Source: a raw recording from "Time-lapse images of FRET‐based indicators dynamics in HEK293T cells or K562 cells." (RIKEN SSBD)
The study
Clustered protocadherins are cell-surface adhesion proteins involved in neuronal self-recognition. The dataset tests FRET indicators of protocadherin binding between cells, comparing original with optimized linkers and matched with mismatched protocadherin pairs.

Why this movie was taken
It is one of several recordings of the matched γB2 pair with optimized linkers. Two separately transfected live HEK293T populations were mixed and imaged 24 h later: one expresses mouse protocadherin γB2 with the donor mTurquoise2 in EC1, the other γB2 with the acceptor Venus in EC5; both lack the intracellular domain. One confocal plane (60x) shows one donor-acceptor cell contact. Two panels show the same 27.6 x 7.2 µm field: top, cyan, donor (405 nm excitation); bottom, yellow, acceptor excited directly at 515 nm, not a FRET channel. 60 frames, about 1.03 s apart, 0 to 60.7 s. Between frame 10 (9.2 s) and frame 11 (10.4 s) a brief full-power 515 nm pulse was aimed at an undrawn 2.8 µm circle, about 54% from the left and 35% from the top of each panel, to bleach Venus. 0.046 µm per pixel after 3x enlargement; lightly smoothed; fixed linear contrast per channel; no drift or fading correction. Imaging temperature is unknown.

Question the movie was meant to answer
Do donor and acceptor signals at the contact change after the bleaching pulse, inside or outside the targeted circle, and how do they behave over the following minute?

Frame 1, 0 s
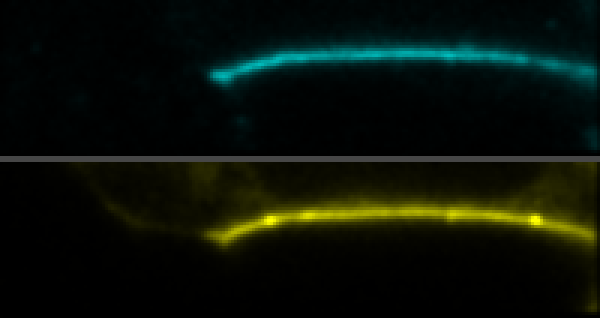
Two HEK293T cells are held together by γB2 protocadherin, and nearly all the visible protein sits where they touch. In crystal structures of γB2 and its relatives, EC1-EC4 of one molecule pairs head-to-tail with EC1-EC4 of its partner on the opposing cell (PMC5106212). Cis contacts near the membrane can link such pairs: in HEK293 cells, γB4 without its intracellular domain forms ordered zigzag arrays between the membranes (PMC11830823). That geometry should bring mTurquoise2 in EC1 close to Venus in EC5 of the partner, so bound donors lose energy to Venus and shine less than they otherwise could. Bleaching Venus should relieve this quenching: donor brightening within the circle would indicate FRET, and any Venus return would show how freely the acceptor protein exchanges.

Before the pulse, donor and acceptor follow the same continuous arc and end at the same contact edge. The Venus cell probably lies above the arc, since its faint free membrane continues past that edge and intracellular haze, likely protein in the secretory pathway, fills parts of that side. The donor cell is then below, its free membrane barely detectable. This enrichment fits trans binding that traps both proteins, without help from the missing intracellular domain. Small Venus-rich spots may be clusters, membrane folds or vesicles. Co-localization alone does not show FRET.

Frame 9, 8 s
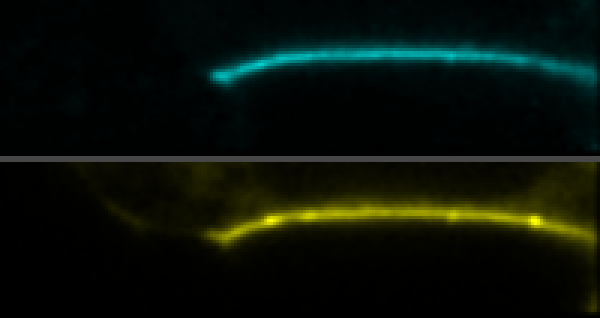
The adhesion holds steady through the baseline: neither the contact edge nor the arc shifts appreciably, so the two cells are not visibly spreading or peeling apart before the pulse. The γB2 proteins remain concentrated along this junction, although a steady pattern cannot tell whether individual molecules are locked in place or exchanging evenly.

The brightest Venus spots also keep their positions for 8 s, which argues against freely travelling vesicles and favours anchored clusters, small membrane folds or docked vesicles. At the brightest one, toward the far end of the contact, the donor is nearly a fifth dimmer than on either side. It may hold acceptor that is not paired across the junction, or excess acceptor may quench the few donors there. A weaker spot nearer the middle does have a faint donor counterpart, as a shared fold or cluster would.

Venus loses about 6% along the contact, and the acceptor cell's haze dims slightly too, probably through imaging bleaching rather than unbinding. The donor averaged along the contact gains 2-3%, barely above its flicker but in the direction expected if losing acceptors relieves quenching. A localized jump after the pulse should still stand out.

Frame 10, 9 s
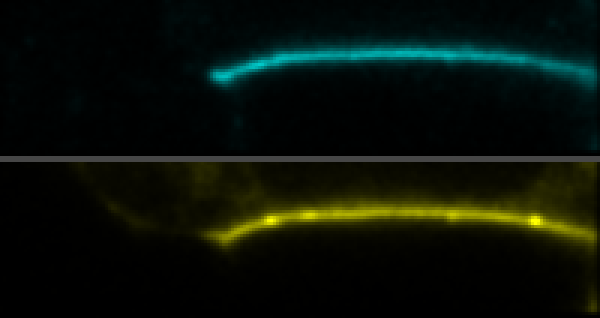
The junction is still at rest in this last view before the pulse. The arc and contact edge stay put, and over this last second neither donor nor Venus changes beyond frame-to-frame flicker, so this is a fair reference for γB2 pairing before the acceptor is bleached.

The Venus spots remain anchored on the junction. The weak spot beyond mid-contact still has its faint donor counterpart, slightly under a tenth brighter than the neighbouring contact, which fits a fold or cluster that holds protein from both cells.

The targeted circle should cover a mostly even stretch of the contact, including the weaker of the two Venus spots nearer the free contact edge. The other prominent spots lie outside it and can serve as landmarks and comparisons. If many donor molecules here are bound to Venus partners, donor should brighten where Venus is lost; similar brightening elsewhere would need another explanation, such as bleaching spreading beyond the circle.

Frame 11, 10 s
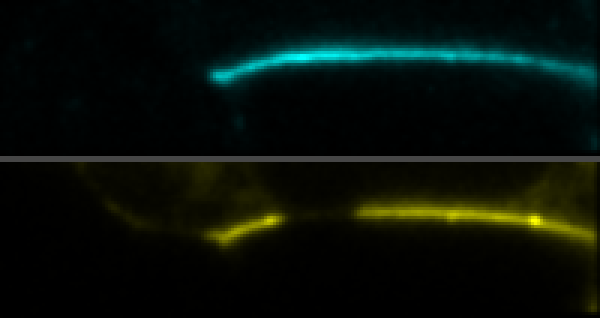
The γB2 donors brighten by about half as soon as their Venus neighbours are destroyed, the response expected if mTurquoise2 had been passing energy to Venus across the junction. If FRET alone is responsible, donors in the middle of this stretch had been losing about a third of their emission. Venus falls to about a tenth along roughly 3.6 µm, wider than the 2.8 µm circle, taking the weaker spot nearer the free edge with it. Bleaching also reaches past the gap: within about a micrometre on either side, including the brighter spot near the free edge, Venus loses about a fifth to a quarter and the donor gains several percent. Farther along, both change little.

The arc and contact edge hold their shape, so donor molecules have probably not gathered here; they have more likely lost their quencher while γB2 stays bound. Some YFPs can photoconvert to a cyan-emitting form, and light that excites YFP can itself brighten some cyan proteins by 10-15% (PMC3072413), which this movie alone cannot exclude. Energy transfer also shows closeness, not binding by itself, and crowding could contribute.

The gap has fairly sharp edges, so little intact Venus protein has entered from the sides within about a second. Whether it is held in the junction needs longer to judge.

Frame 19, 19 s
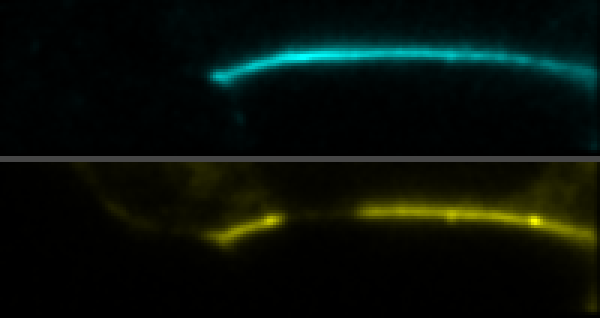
The γB2 acceptors stay almost fixed in the junction: nine seconds after the pulse, the bleached stretch has hardly refilled and its edges are as sharp as at first. The faint Venus trace inside it gains only 2-3% of the original signal, within the first few seconds and all along the gap rather than from its edges. A little Venus leaving a reversible dark state, or a small mobile pool, could explain that. A freely diffusing membrane protein, at a typical 0.1 µm²/s or more, would have spread about a micrometre or further by now and blurred the edges. Trans pairing combined with cis contacts in a lattice probably holds the molecules, although crowding or slow diffusion for another reason could also do so.

The donors within the gap remain brighter than their neighbours, as expected if they still sit beside bleached Venus and few intact acceptors have arrived to quench them again. Their persistence does not itself measure donor mobility, and an immobile photoproduct of Venus would look similar.

The contact and the surviving Venus spots keep their places. Since just before the pulse, Venus has dimmed by about 8% outside the gap and its flanks, while the donor there has gained about 3%. Imaging bleaching with slight relief of quenching is therefore likelier than unbinding.

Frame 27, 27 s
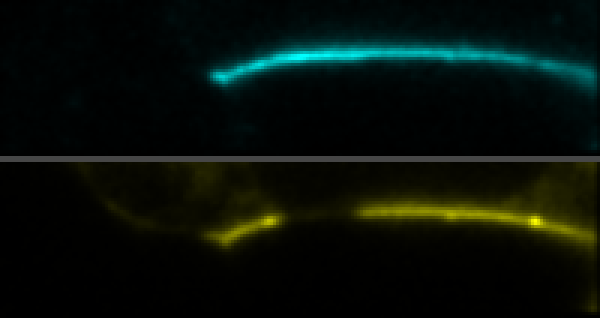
The γB2 junction still does not remix: 17 s after the pulse, the bleached stretch keeps its width, and intact Venus on either side stops at nearly the same edges. A faint trace of Venus crosses the gap but does not clearly strengthen, so neither sideways movement nor delivery from inside the acceptor cell has replaced much of the bleached protein. Edges this steady suggest an effective diffusion below roughly 0.01 µm²/s, which strengthens the case for molecules held in place, though not for a lattice specifically.

The donors stay brighter along the gap, and this zone neither visibly widens nor fades, as expected if mTurquoise2 remains beside bleached Venus. An immobile photoproduct would still look the same.

The anchored Venus spots and the contact edge hold their places. A faint donor speck below the contact edge, probably free membrane or a vesicle in the donor cell, becomes indistinct, perhaps by leaving focus.

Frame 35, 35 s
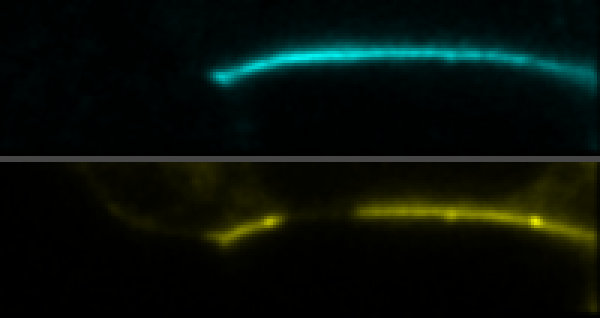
The γB2 junction remains locked: 25 s after the pulse, the bleached stretch keeps its width and nearly the same edges, with no clear gain in the faint Venus trace across it. The longer wait without visible spreading tightens the earlier limit on acceptor mobility. Even the Venus-rich spot bordering the gap on its free-edge side stays put and dims a little without visibly feeding protein into the gap, so it behaves like an anchored cluster or fold rather than a mobile reserve. Venus also fades mildly elsewhere, so continued imaging bleaching is the simplest explanation.

The donors stay brighter along the gap, varying only within flicker, as expected if they still lack intact Venus partners. This persistence still cannot separate lasting relief from quenching from an immobile photoproduct.

The faint donor speck below the contact edge comes and goes again, so its earlier disappearance was not a lasting loss; it probably hovers near the focus or detection limit.

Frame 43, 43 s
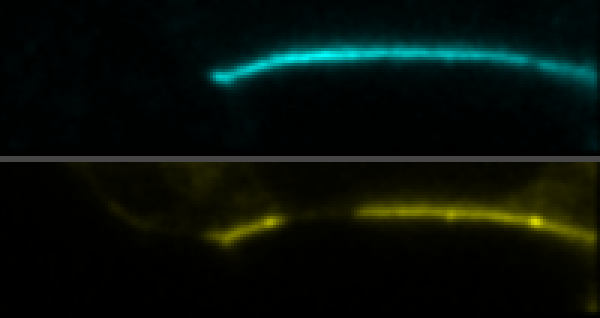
The γB2 junction still has not remixed 33 s after the pulse. The bleached stretch keeps its width, its edges have not measurably broadened, and the faint Venus trace across it does not grow beyond flicker. Most acceptor molecules therefore have an effective diffusion below roughly 0.001 µm²/s. Since these proteins lack the intracellular domain, that domain cannot be what holds them directly. Extracellular trans and cis binding remains the likeliest hold, as in the ordered arrays that γB4 forms between HEK293 cells when its intracellular domain is removed (PMC11830823), though crowding is still possible.

The Venus cell's free membrane wavers slightly beyond the contact edge, while the junction and its anchored spots stay put. Any supply of protein from that membrane is therefore not visibly reaching the gap. The spot bordering the gap dims further, along with Venus elsewhere, consistent with continued imaging bleaching. Outside the gap the donor is now about 7% brighter than just before the pulse, while Venus has lost over a fifth, as expected if slow acceptor loss relieves quenching there too.

The donors remain brighter along the gap without a clear decline, so re-quenching by fresh Venus is not evident.

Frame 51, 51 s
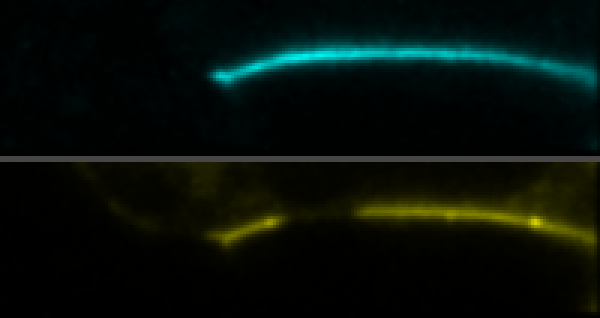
The γB2 junction stays locked 41 s after the pulse: intact Venus still stops at nearly the same edges, and the faint trace across the bleached stretch does not strengthen beyond flicker. This stability does not require each bond to be long-lived. Individual γB2 pairs could break and re-form in place, because neighbouring bonds would probably keep a released molecule from travelling far.

The donors along the gap remain brighter than those further along the contact, again without clear re-quenching. Outside the gap, Venus has lost about a quarter since just before the pulse, including at the anchored spots, and the donor has gained about 8%. That slow opposite drift is what weak acceptor bleaching should produce where donors sit close to Venus, so the whole junction probably carries FRET, not just the targeted stretch. A photoproduct of Venus could also contribute.

The Venus cell's free membrane has become fainter beyond the contact edge, by about the same fraction as Venus in the junction. Imaging bleaching is enough to explain this, without loss of protein or of focus.

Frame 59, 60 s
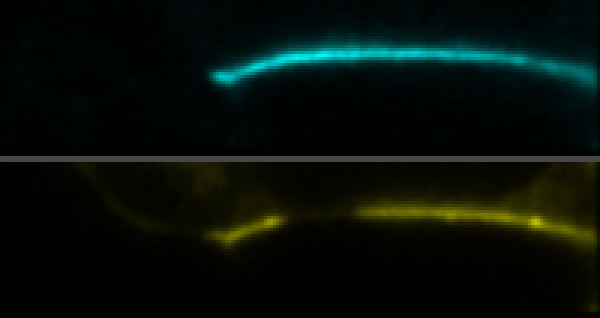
The γB2 junction nears the end of the movie as it has been since shortly after the pulse: 50 s on, intact Venus still stops at nearly the same edges, and the faint trace across the bleached stretch has not grown beyond flicker. Over this minute, most acceptor molecules neither moved appreciably along the contact nor were replaced from the cell's interior, as expected if adhesive binding holds them in place.

The donors in the gap stay brighter than those further along the contact, but have slipped by a few percent from their plateau. Since no Venus has returned, donor bleaching by the imaging light is likelier than re-quenching. Their prompt, local and lasting brightening fits FRET between closely apposed γB2 molecules. Showing that this closeness needs matched binding would take the mismatched pairs, and an immobile Venus photoproduct remains possible.

Outside the gap and its flanks, Venus has lost nearly 30% since just before the pulse while the donor has gained about 8%, a smaller and slower version of the response in the gap. The Venus cell's free membrane is still faint, having dimmed about as much as the junction, as continued imaging bleaching would cause.

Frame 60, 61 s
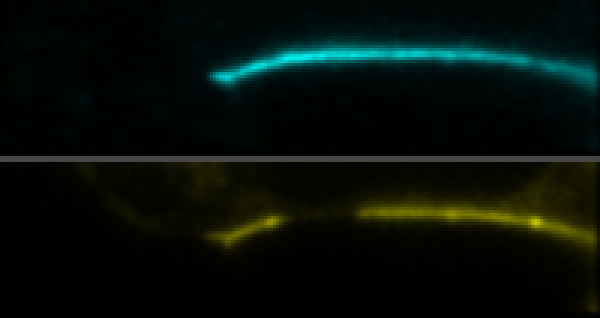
The γB2 junction does not visibly change over this last second. Intact Venus still stops at the same edges of the bleached stretch, the trace across it is no stronger, and the anchored spots and contact edge keep their places. The small shifts in brightness along the donor arc are no larger than earlier flicker, so they indicate neither re-quenching nor molecular movement.

Donors remain bright along the bleached stretch and dimmer in the neighbouring contact, but the contrast is softer than at first because donors outside have slowly brightened as Venus faded there. Next to the gap, where the pulse also bleached some Venus, the donor is now roughly 15% above baseline, between the gap and the far contact. Donor gain thus follows Venus loss along the junction, which supports FRET, although a Venus photoproduct could follow it too. The minute ends with acceptors still held in place and little detectable replacement, while slower exchange over many minutes remains untested.

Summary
Two HEK293T cells adhere through γB2 protocadherin, which is concentrated at their contact and sparse on free membrane. In crystal structures of γB2 and its relatives, EC1-EC4 pair head-to-tail across the junction (PMC5106212), which should bring donor mTurquoise2 in EC1 near Venus in EC5 of its partner and let Venus quench it. From 0 to 9 s the junction kept its shape, with Venus slowly fading. At 10 s, just after the pulse, Venus fell to about a tenth along about 3.6 µm of contact, and the donor brightened by about half over nearly the same stretch. This fits loss of an energy acceptor while the proteins stayed in place. From 10 to 61 s the gap kept its width and edges, the faint Venus trace within it gained only 2-3% of the original signal in the first seconds, and the donor stayed bright. Most acceptors therefore neither moved far along the junction nor were replaced, probably because trans and cis binding hold them, although crowding could contribute. Venus elsewhere faded by nearly 30%, most likely through imaging bleaching, while the donor there rose by about 8%.

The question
Yes. Between 9 and 10 s, Venus fell by about 90% and donor rose about 50% over the targeted stretch, somewhat wider than the circle. Within about a micrometre of the gap, Venus lost about a fifth to a quarter and donor rose several percent. Farther away neither jumped, but over the following minute Venus faded and donor slowly rose, as expected if acceptor loss relieves quenching there too. From 10 to 61 s, the gap hardly refilled and its donor stayed far brighter than before the pulse, slipping a few percent late, probably through donor bleaching. The movie answers clearly where and when the signals changed, but only partly shows why. FRET is the likeliest cause: in two recordings with the original linkers, a similar Venus loss raised the donor by only about 18%, against 25-48% in four with optimized linkers. Venus photoconversion is still not excluded, and dependence on matched binding needs the mismatched pairs. Frames at 0, 9, 10, 27 and 61 s show this.

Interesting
1. Acceptors without an intracellular domain stay almost fixed for 50 s, although they must once have reached the contact. The junction may capture mobile protein and then lock it; γB4 without its intracellular domain forms ordered arrays between HEK293 cells (PMC11830823). Immobility is clear here, the cause less so, and it may differ between contacts: in another matched recording Venus partly returned and the donor declined. Bleaching Venus on free membrane, and at contacts of cis- or trans-binding mutants, would test it.

2. The brightest Venus spot, toward the far end of the contact, stays put where the donor is nearly a fifth dimmer than beside it. It may be unpaired acceptor in a cluster, membrane fold or docked vesicle, or excess acceptor quenching the donors there. The anchoring is clear, its identity uncertain. Bleaching the spot itself, surface-only labelling or electron microscopy could distinguish these.

3. Donor gain follows Venus loss along the whole junction: largest in the gap, intermediate beside it and smallest far away, where only imaging light bleached Venus. This suggests that FRET is present all along the contact. The trend is clear; FRET is likely, while a Venus photoproduct or slow donor arrival is less certain. Cells with Venus alone or donor alone, and mismatched pairs, would separate these.

